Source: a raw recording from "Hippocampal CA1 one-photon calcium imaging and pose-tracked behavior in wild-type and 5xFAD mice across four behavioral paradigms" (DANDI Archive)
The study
A collection of miniscope recordings from dorsal CA1 of freely moving mice in open fields and a contextual fear task, made for asking how cells represent place, movement, objects and context across days, genotypes and treatments (saline or MK-801).

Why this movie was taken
It is one recording of many, not chosen for its content. Mouse F07, a 12-month-old male 5xFAD (amyloid model of Alzheimer's disease), explores a round 98 cm arena on day 1 of 3, with no injection that day. Neurons express GCaMP6s (AAV, CAG promoter), brighter when calcium rises, imaged through a GRIN lens. Left: fluorescence, fixed contrast. Right: dF/F above each pixel's 30th percentile in the clip, diffuse background removed, black 0 to white +14.5%; field-wide changes show only on the left. The 59.44 s clip (178 frames, about 0.34 s apart, 10 raw frames averaged each) starts 543 s into the session. Pixels 2.41 µm. Scored behaviour: mostly 7-21 cm/s until about 28 s, then 0-4 cm/s; rearing 8.2-9.0 s; centre zone 18.7-20.5 s; by the wall from 24.7 s. The source video was motion-corrected and lossily compressed (blocky texture); no bleaching correction was added.

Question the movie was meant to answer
Which CA1 cells show calcium changes, when, and does their activity relate to the mouse's movement or position?

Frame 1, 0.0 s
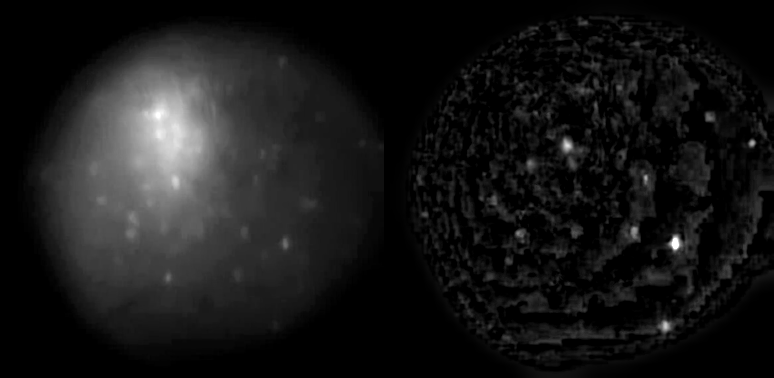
The cells here are dorsal CA1 neurons, most of them probably pyramidal cells, although the CAG promoter would not exclude interneurons. Pyramidal cells combine CA3 and entorhinal input and, in other work, fire sparsely, often in bursts when the animal crosses a particular place. Each burst opens voltage-gated calcium channels, and GCaMP6s brightens as calcium binds. The indicator decays over about a second or more, so a bright soma reports recent firing rather than single spikes. The recording asks which cells do this as the mouse first runs and later slows by the wall. In 12-month-old 5xFAD mice, amyloid and gliosis are known to disturb such activity, but no plaques are visible here and one animal cannot show a genotype effect.

The network is now in a sparse state while the mouse moves. One soma is far above its own baseline, a few others are moderately raised, and most of the field is near baseline. As this is the first frame, those transients could be rising or decaying. The intensely fluorescent patch in the raw view hardly stands out in dF/F, so it probably reflects dense expression or out-of-focus neuropil rather than a hotspot of firing.

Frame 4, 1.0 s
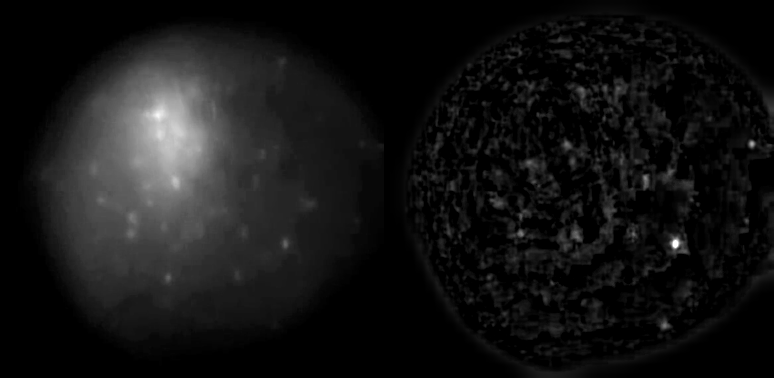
Most of the moderately active cells are now coming down from earlier bursts, which settles what the first frame left open: those transients were decaying. The soma beside the densely expressing patch fades step by step, as do the cell next to the brightest soma and one near the lower edge of the field. None of them flares again. Such a fall over about a second fits GCaMP6s releasing calcium as pumps and exchangers clear it from the cytosol, so these cells probably fired before the clip began and have since fired little.

The brightest soma stays at the dF/F display ceiling, so it may still be firing or may have started its decay from a higher peak. A cell near the field's outer edge also holds its signal, so decline is not uniform. No new soma clearly switches on. The mouse's running could carry it out of some cells' place fields, but one second cannot test that.

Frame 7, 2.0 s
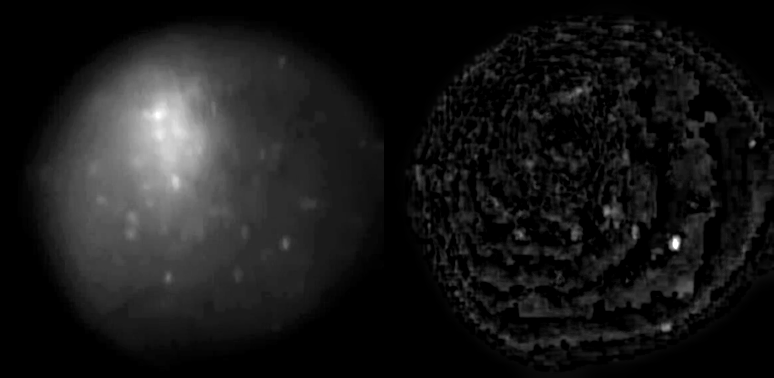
A small change of active cells is under way while one neuron stays strongly active. Two cells between the brightest soma and the middle of the field rise modestly. One appears at about 1.3 s and is already softening by 2.0 s. The other, beside the brightest soma, is the cell that had been fading at 1.0 s; it rises again by 1.7 s and is slipping back by 2.0 s. Both probably fired brief bursts that let calcium in, so the second had not gone silent, though they stand only a little above the flickering background.

The cell above them sinks into that background by 1.7 s, and the outer-edge cell, which had held its signal, now dims step by step, as expected when clearance outpaces new entry. The brightest soma has stayed at the display ceiling for two seconds, so repeated firing or slow decay from a much higher peak both remain possible. Running at 7-21 cm/s, the mouse would cover roughly 7-21 cm per second, so place-field entry and exit could explain this turnover, but a single pass cannot show it. The diffuse light of the whole field also rises by about a sixth during this second, perhaps as summed neuropil and out-of-focus activity, though optics could do the same. The broad blocky patches in dF/F are probably compression, not neuropil activity.

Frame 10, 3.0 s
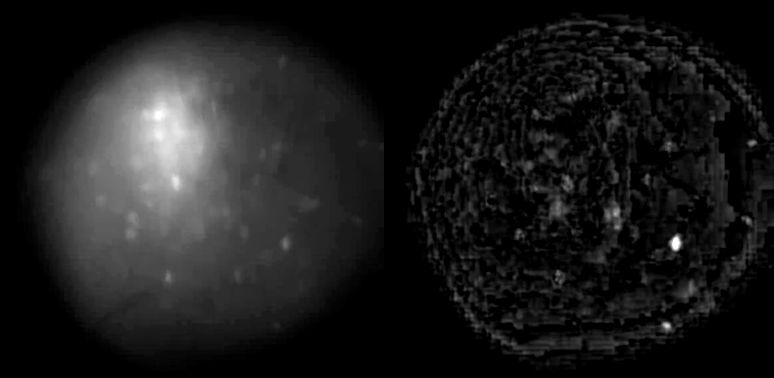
The slow turnover of active cells continues, with one cell near the lower edge of the field now recruited again. That soma, which had faded by 1.0 s, is dim at 2.4 s and then brightens through 2.7 and 3.0 s. The stepwise rise fits a fresh burst adding calcium faster than it is cleared, so its earlier decay did not mean it had fallen silent for long.

Meanwhile the cell beside the brightest soma sinks toward background by 2.7 s. The mid-field signal persists and resolves into two adjoining spots, perhaps neighbouring cells or one cell with out-of-focus neuropil. A fainter patch beside it rises from 2.7 s, but is too diffuse to assign to a soma.

The brightest soma remains at the display ceiling. Three seconds without visible decay makes continued firing more plausible, though clipping still hides its course. In the raw view the diffuse light of the whole field climbs a further tenth as mean speed goes from 7 to 18 cm/s. More neuropil and out-of-focus firing during running could do this, as could tissue movement or blood flow. Re-entry into a place field could explain the lower-edge cell's return, but the mouse's path is not shown.

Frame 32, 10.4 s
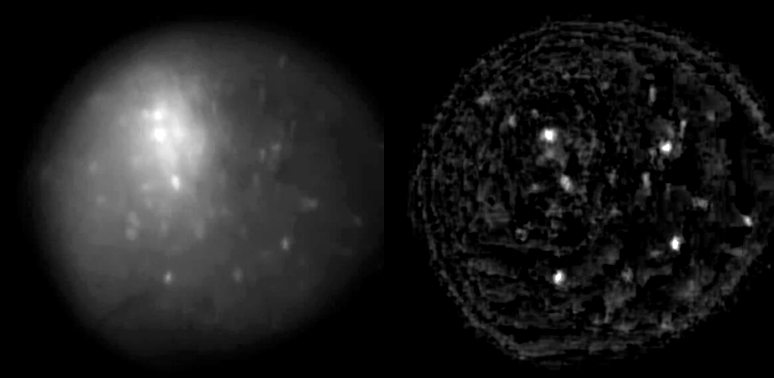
CA1 shifts to a different set of active cells, with more somata clearly above baseline by 8-10 s. The mid-field pair fades by about 6.7 s, and the lower-edge cell, strong again at 5.0-7.7 s, has lost more than half its peak by 10.4 s. At the lower end of the densely expressing patch one soma, active since about 4 s, stays raised, and another just beyond it flares to the dF/F ceiling at 7.1-7.4 s and is largely gone by 8.4 s, as expected after one short, intense burst. A soma near the lower middle brightens by 4.4 s, dips, then climbs strongly by 9.1 s, suggesting renewed bursts. Above the brightest soma, one cell rises sharply between 6.7 and 8.1 s and remains high, while another peaks near 8.1 s and fades. At the outer edge, a second cell turns on near 3.7 s while the first fades out.

Within the patch, two neighbouring somata take turns: the lower leads at 8.1 s, then fades as the upper becomes intense by 10.4 s. The patch therefore does contain active cells, despite its earlier quiet.

The brightest soma shrinks slightly, so sustained firing may be easing. Rearing was scored at 8.2-9.0 s, but several cells had risen by 8.1 s, so rearing alone does not explain the change; position remains possible.

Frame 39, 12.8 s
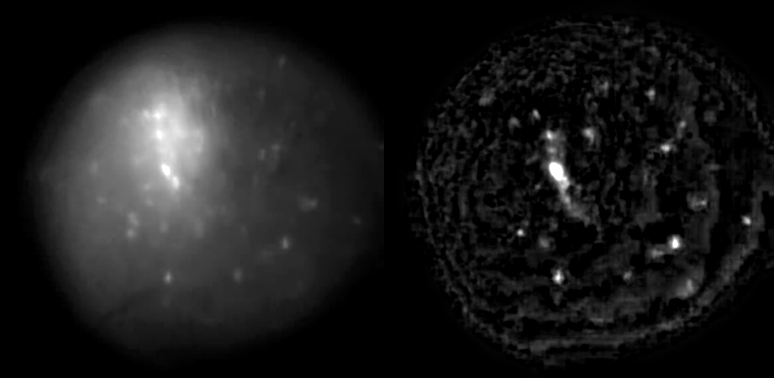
A neuron at the lower end of the densely expressing patch suddenly becomes the most strongly active cell there. It is not distinct at 11.4 s, reaches the dF/F ceiling by 12.1 s and stays there through 12.8 s. It also appears in the raw view as a new bright soma beside an already visible one, so the rise is real. Such a fast rise fits an intense burst that lets in calcium faster than it is cleared. A tapering streak runs from it past the neighbouring soma and lengthens by 12.8 s. This could be calcium in a dendrite lying obliquely in the focal plane, but the neighbour, which was already active before 10.4 s, and out-of-focus neuropil probably contribute.

The patch's upper soma, intense at 10.4 s, declines steadily, and a cell beside it flares at 11.4 s and is fading by 12.8 s. The cell above the original brightest soma also decays, while that soma persists. Activity is therefore passing among nearby cells rather than rising together. In other CA1 recordings, near neighbours have firing fields no more alike than distant cells [PMC12933062], so cell-specific input, with position as one possible source, would fit.

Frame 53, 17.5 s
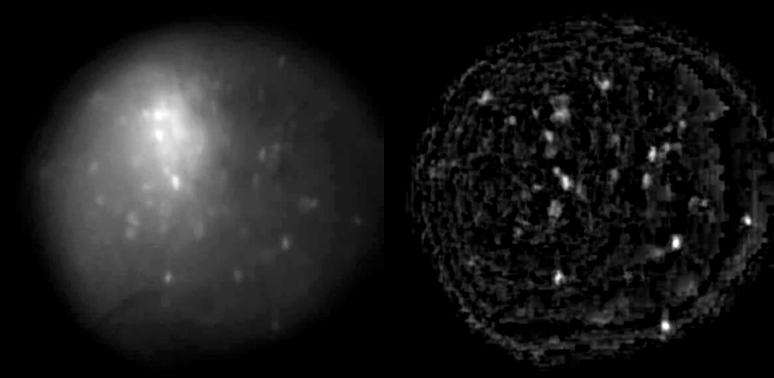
The intense burst in the densely expressing patch winds down while its neighbour takes over. The flaring neuron stays near the dF/F ceiling at 13.4 s, then shrinks steadily and is only a faint spot by 17.5 s. The slow fall fits calcium clearance from a high peak, perhaps prolonged by a few further spikes. The adjoining soma strengthens by 14.4-15.1 s and outlasts it, so it probably fired its own burst. The tapering streak has broken into this soma and a separate diffuse patch, which weakens my earlier dendrite reading.

Elsewhere, new cells join. Toward the brightest soma's side, one neuron becomes compact by 14.4 s and stays active as the cell beside it fades. Another turns on near the top by 15.8 s. The lower-edge cell, faint since about 10 s, jumps back to the dF/F ceiling at 16.8 s, so one neuron has fired in separate bouts. The lower-middle soma dims, then recovers by 17.5 s, suggesting renewed firing. The brightest soma persists throughout. This recruitment precedes scored centre entry at 18.7 s, so crossing that boundary did not trigger it, though the approach path might have contributed.

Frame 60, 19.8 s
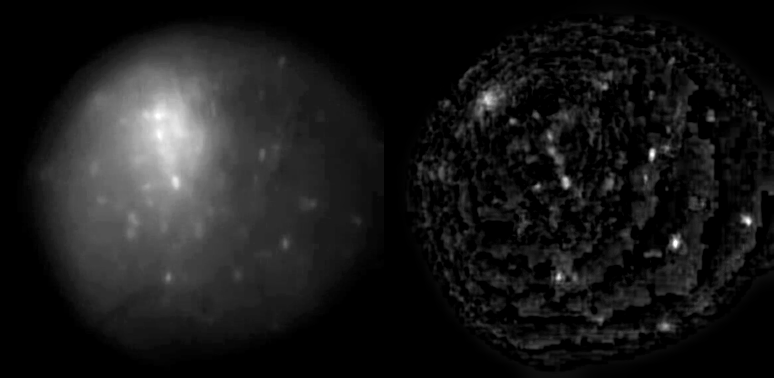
The active set thins as the mouse approaches and enters the centre, after one last brief rise in the densely expressing patch. Its upper cells brighten together at 17.8-18.1 s, then fade by 19.8 s, while the soma that outlasted the earlier flare declines only slightly. The lower-edge and lower-middle neurons also weaken over one to two seconds, as does one of the cells above the brightest soma. These graded falls fit calcium clearance after firing drops, rather than abrupt silencing by inhibition, which GCaMP6s could not resolve anyway.

The brightest soma and its other active neighbour persist, and the second outer-edge cell, which replaced the first early in the run, strengthens modestly by 19.8 s. A broad signal also grows at the patch-side margin from 19.5 s. It could be an out-of-focus cell or neuropil, but the field's edge shifts too, so residual motion may contribute. Most declines begin around the scored centre entry at 18.7 s, so a position effect is plausible, though one crossing cannot establish it.

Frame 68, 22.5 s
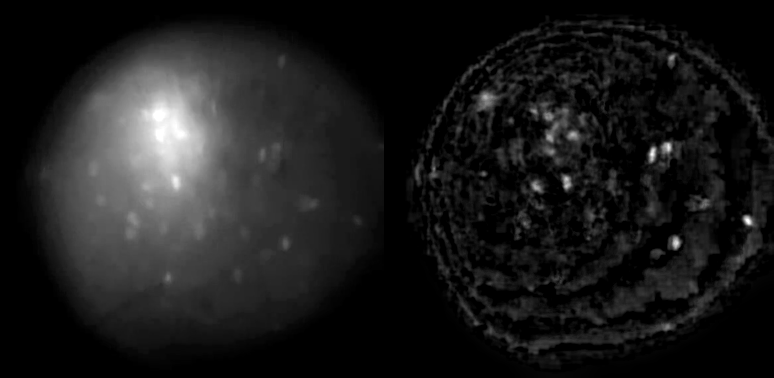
The densely expressing patch becomes active again as the mouse leaves the centre, with its cells firing in succession. The upper soma, faintly raised at 20.1 s, jumps at 20.5 s together with an arc of signal along one side of the patch, then fades by 21.5 s. A cell on the opposite side is most evident at 21.5 s, and one deeper in the patch flares at 21.8-22.2 s and is already weaker at 22.5 s. Such staggered peaks suggest separate brief bursts, although overlapping cells and scattered neuropil light blur the arc.

Outside the patch, the active neuron above the brightest soma is joined by its neighbour, which rises by 20.8 s and stays up, probably through continued firing. A separate top cell, nearer the rim than the one recruited at 15.8 s, also strengthens, while the lower-middle soma dims further. The brightest soma, now losing some of its signal, and the second outer-edge cell remain active.

The first weak rise precedes centre exit at 20.5 s, but the main jump coincides with it, so one exit can neither exclude nor establish a link. The diffuse patch-side margin signal lasts throughout, making an out-of-focus source more plausible than a passing shift.

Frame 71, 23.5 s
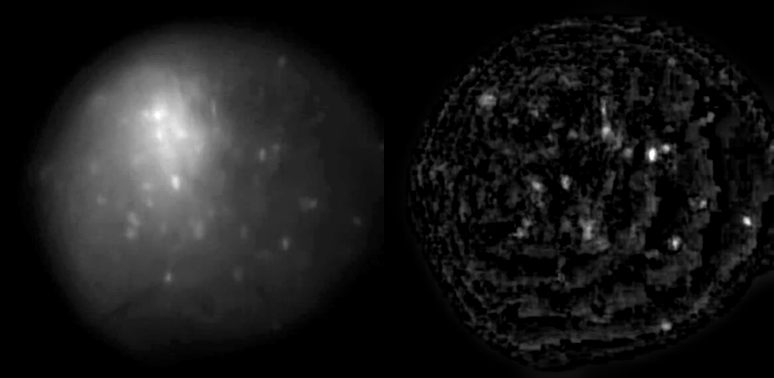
The patch's succession of bursts ends, and activity shifts to cells outside it. The patch's somata sink almost to background by 23.2-23.5 s, with no equally strong cell replacing them inside it. Above the original brightest soma, one neuron stays at or near the dF/F ceiling, probably still firing, while its neighbour fades from 22.8 s. That brightest soma is now dimming too, and the top cell weakens by 23.5 s, so calcium clearance is outpacing entry in both.

Toward mid-field, a diffuse signal gathers from 22.8 s and holds, probably blurred light from one or more active cells. At the patch's border, a compact spot with a thin process-like streak strengthens over 23.2-23.5 s. It could be a soma and dendrite filling with calcium, but the raw patch dims and changes texture at the same time, so a slight shift in focus or position could create the streak and exaggerate the patch's fall. None of this coincides with a scored boundary crossing; wall contact comes later, at 24.7 s.

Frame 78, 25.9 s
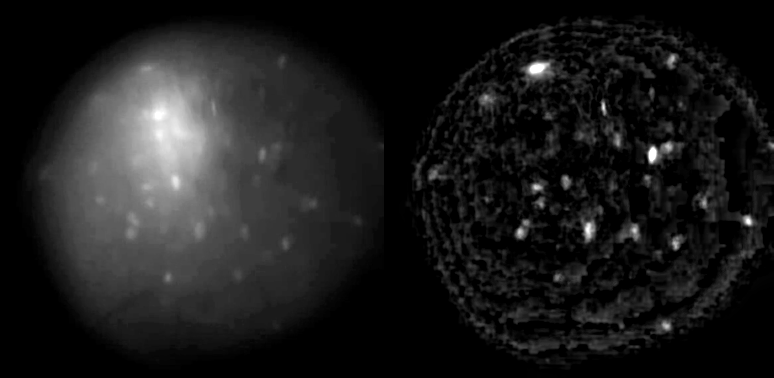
A neuron at the upper edge of the densely expressing patch fires what is probably an intense burst. It is absent at 23.8 s, bright by 24.2 s, at the dF/F ceiling by 24.9 s and only slightly smaller at 25.9 s. It also appears as a new spot in the raw view, so calcium entry explains it better than a focus shift. A cell deeper in the patch rises at 24.2 s too, but fades by 25.5 s, as expected after a weaker burst.

The mid-field signal condenses into a distinct soma by 24.9 s, joined by a neighbour from about 25 s, while a cell pair below the patch strengthens by 24.2 s. The top cell recovers from 25.2 s, suggesting renewed firing. The spot at the streak's base fades while the streak sharpens, which weakens the soma-and-dendrite reading.

The upper-edge and below-patch rises precede scored wall arrival at 24.7 s. Tuning to the approach path remains possible, but arrival itself did not trigger them.

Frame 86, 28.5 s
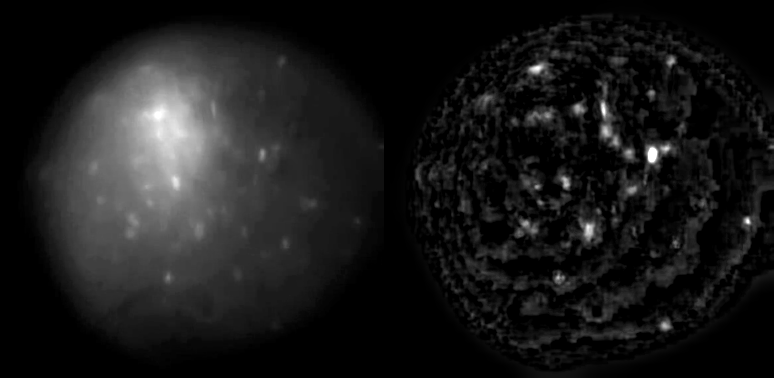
The strongest recent burst is winding down, with no broad silencing as the mouse slows at about 28 s. The neuron at the patch's upper edge shrinks gradually from 25.9 to 28.5 s, as expected if calcium is cleared after intense firing, perhaps with a few added spikes. The mid-field soma persists while its neighbour weakens by 26.9 s and is nearly lost by 28.2 s. The lower-edge cell brightens by 26.9 s, then fades by 28.2 s, probably after a short burst. The neuron above the original brightest soma is clipped in dF/F, but in the raw view it keeps brightening until about 28 s, so its calcium builds up through the end of the run and then levels off.

The diffuse light of the whole raw field drops by about 9% between 26.9 and 28.5 s, together with the fall in speed. Less neuropil and out-of-focus firing could explain this, but so could tissue movement or blood flow.

Between 27.5 and 28.2 s, a beaded arc appears from the border streak toward the strongest neuron. A process or a row of cells filling with calcium could produce it, but the field's edge and the raw patch's texture change at the same moment, so residual motion or a focus shift is at least as likely. The sharper losses at 28.2 s deserve the same caution, and cannot yet be assigned to slowing.

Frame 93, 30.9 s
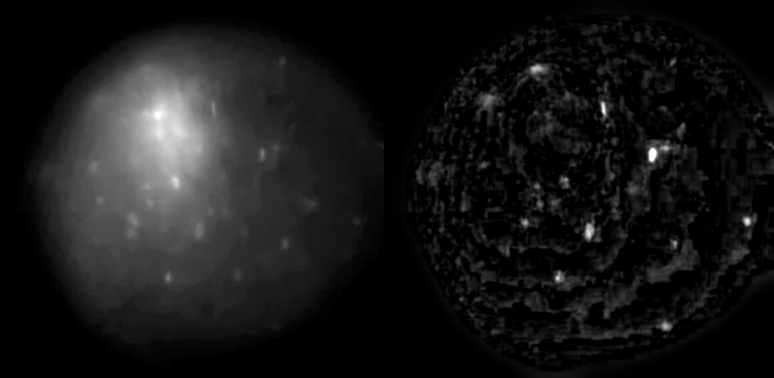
The active set thins as the mouse slows by the wall, mainly because existing transients decay and few new ones start. The upper-edge patch neuron keeps dimming, the below-patch cells shrink to faint spots by 30.6-30.9 s, and the top cell is weaker by 30.9 s. These losses stretch over several seconds, longer than one short burst would leave, so firing probably tapered rather than stopped. Less place-driven input during slow movement could contribute, but several declines began earlier.

The neuron above the original brightest soma still fills the dF/F ceiling, but the raw view shows that it has already lost about a quarter of its contrast since 28 s, so its calcium is falling as the mouse slows. Silencing is not general: the mid-field soma fades only slightly and the second outer-edge cell persists, so both probably still fire. The lower-edge cell holds steady, and the lower-middle soma becomes a little more distinct.

The beaded arc fades stepwise and is gone by about 30.2 s, while the border streak remains. That graded loss makes calcium decay in a row of cells somewhat more plausible than I allowed, though a slow focus drift could look the same. The streak's separate course argues against one continuous process.

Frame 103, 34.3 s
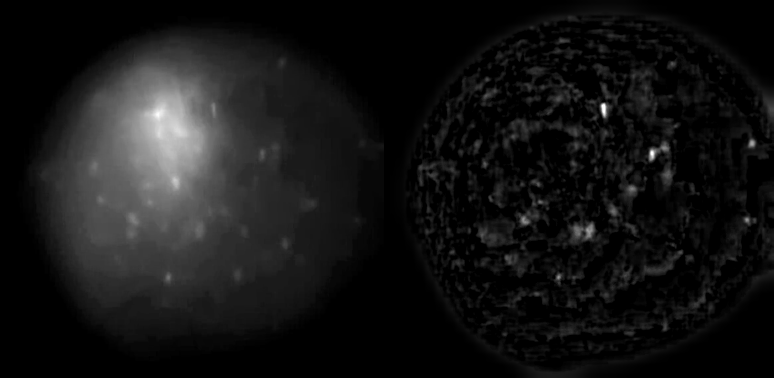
A new burst occurs while the mouse is nearly still by the wall, so slowing has not shut CA1 down. A soma beside the border streak, absent at 30.9 s, is bright by 31.6-31.9 s, fades through 33.2 s and is almost lost by 33.6 s. Its fast rise and slower fall fit brief firing followed by calcium clearance. It lies where the patch's side cell flared at 11.4 s during the run, so probably one neuron fires in both states. A faint arc links it to the streak at 31.9 s, but the streak stays bright after the soma fades, so they are probably separate sources.

A neighbour of the mid-field soma, on the side away from the brightest soma, appears by 32.6 s and holds while the mid-field soma weakens. The neuron above the original brightest soma has visibly shrunk in dF/F by 33.2 s and stands at about half its raw peak contrast, suggesting that its long firing is easing, while its neighbour persists. The patch's upper-edge cell finishes its decay. At the outer edge, the cell active in the first seconds returns by 33.2 s as the second one fades.

In other work, sharp-wave ripples can recruit CA1 cells during rest, and CA1 place cells can keep encoding location in stationary mice [PMC13400744]. Either could contribute here, but this imaging cannot tell them apart.

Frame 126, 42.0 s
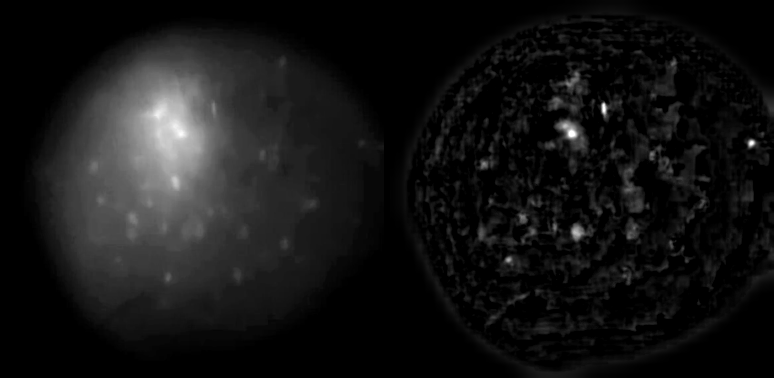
CA1 keeps changing its active cells while the mouse barely moves by the wall, so changes in position become a weaker explanation for this turnover. At 41.0 s two adjoining somata in the densely expressing patch, about 22 µm apart, reach the dF/F ceiling within the same third of a second. By 42.0 s one is already fading while the other stays intense. The raw view shows both as separate new spots, so two neurons probably burst together and then cleared calcium or fired on independently. The longer-lasting one lies where a patch cell flared at 21.8 s, during the run.

The neuron above the original brightest soma continues its long decline and is nearly at background by 42.0 s, as expected from tapering firing plus calcium clearance. The mid-field soma also fades while its neighbour strengthens by 38.3 s and holds, so separate drive is likely. The first outer-edge cell becomes more intense by 40.6-42.0 s. The diffuse light of the raw field bottoms out near 36 s, about a third below its running level, then partly recovers.

The border streak persists almost unchanged for so long that a small lasting focus shift rivals sustained calcium. Rest-related replay, a ripple or local head and sensory cues could drive the paired burst, but none is measured.

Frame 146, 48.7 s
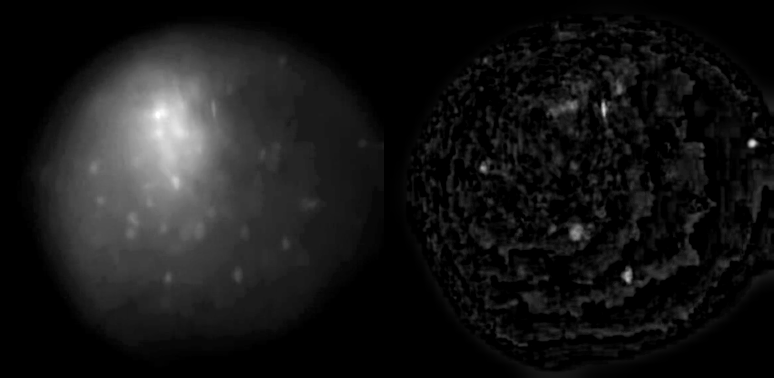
CA1 briefly recruits several neighbouring cells in the densely expressing patch, then lets them fall quiet while the mouse stays nearly still. The soma still intense at 42.0 s is joined by 43.0 s by one above it and a weaker one beside it. The side cell strengthens by 44.3 s, when another stands out below. These two lie where patch neurons burst during the run, near 10 s and 12 s, so probably the same cells are recruited in both states. The raw patch also brightens and shows separate somata, so calcium really rose, although scattered light probably blurs their boundaries.

The decays differ. The first soma drops by 44.3 s but swells slightly at 46.3 s, perhaps from a few new spikes, the side cell fades by 46.3 s, and the upper cell lasts until 47.7 s. Shared input with cell-specific firing could explain this; a ripple or replay event remains a guess.

Outside the patch, a lower-field soma rises from 43.0 s and holds through 48.7 s, while the mid-field neighbour and the first outer-edge cell stay active. Low speed therefore coexists with both brief bursts and sustained activity.

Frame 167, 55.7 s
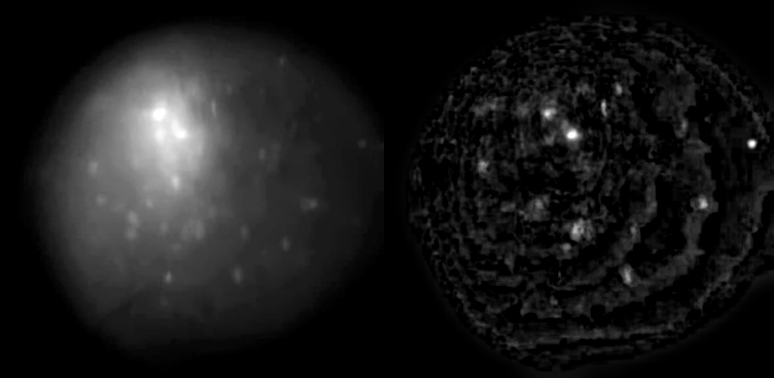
After a quiet pause of about two seconds, CA1 recruits neighbouring cells in the densely expressing patch one after another, although the mouse is still nearly stationary. An upper soma is bright at 51.0 s, then fades as a second one below it reaches the dF/F ceiling by 52.1-52.4 s and falls to a faint spot by 54.4 s. A third soma close by is intense by 55.7 s, while another at the patch's upper side, visible from 53.4 s, strengthens. The second and third lie where the two adjoining somata fired together at 41.0 s, yet now they rise more than three seconds apart. They are therefore different neurons whose coupling is loose: the same pair can be recruited jointly or separately.

Outside the patch, a cell close to the earlier below-patch pair is bright at 52.4 s and nearly lost by 54.4 s, and a soma between the lower-field and outer-edge cells rises from 53.4 s. The lower-field soma peaks near 51 s and declines as clearance overtakes entry, whereas the first outer-edge cell stays strong. Staggered timing within one resting spell argues against a single shared synchronous event here; a series of ripples or local cues is only a guess.

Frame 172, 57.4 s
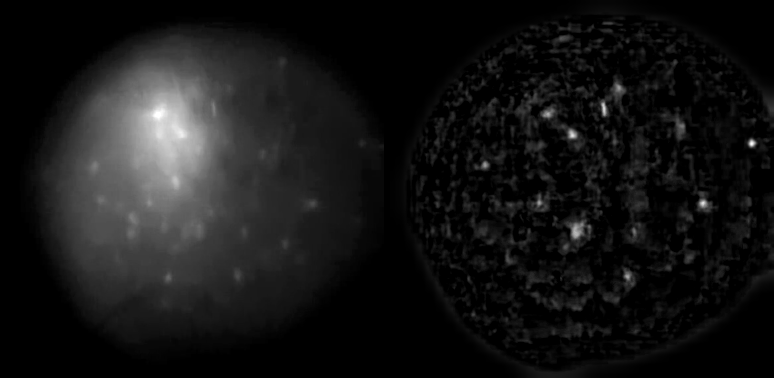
The latest run of bursts in the densely expressing patch dies down without another strong cell taking over, while the mouse stays nearly still. The soma that was intense at 55.7 s shrinks steadily through 57.4 s, whereas the patch's upper-side cell holds its level until about 56.8 s and then dims. Calcium clearance now probably exceeds entry in the first, while a few late spikes may have kept the second up for longer.

Two weaker cells outside the patch core rise meanwhile. One, on the side facing the nearer field margin, peaks around 56.4-56.8 s and is already smaller by 57.4 s. The other, between the patch and the mid-field cells, becomes compact by 56.8 s and then weakens, as expected after brief, modest firing.

The mid-field neighbour, the first outer-edge cell and the soma beyond the lower-field cell persist. The lower-field soma flickers up at 56.8 s and is back near its earlier level by 57.4 s. Longer-lasting activity therefore continues in some cells as the patch quiets, so the stationary state does not set one common level of CA1 activity.

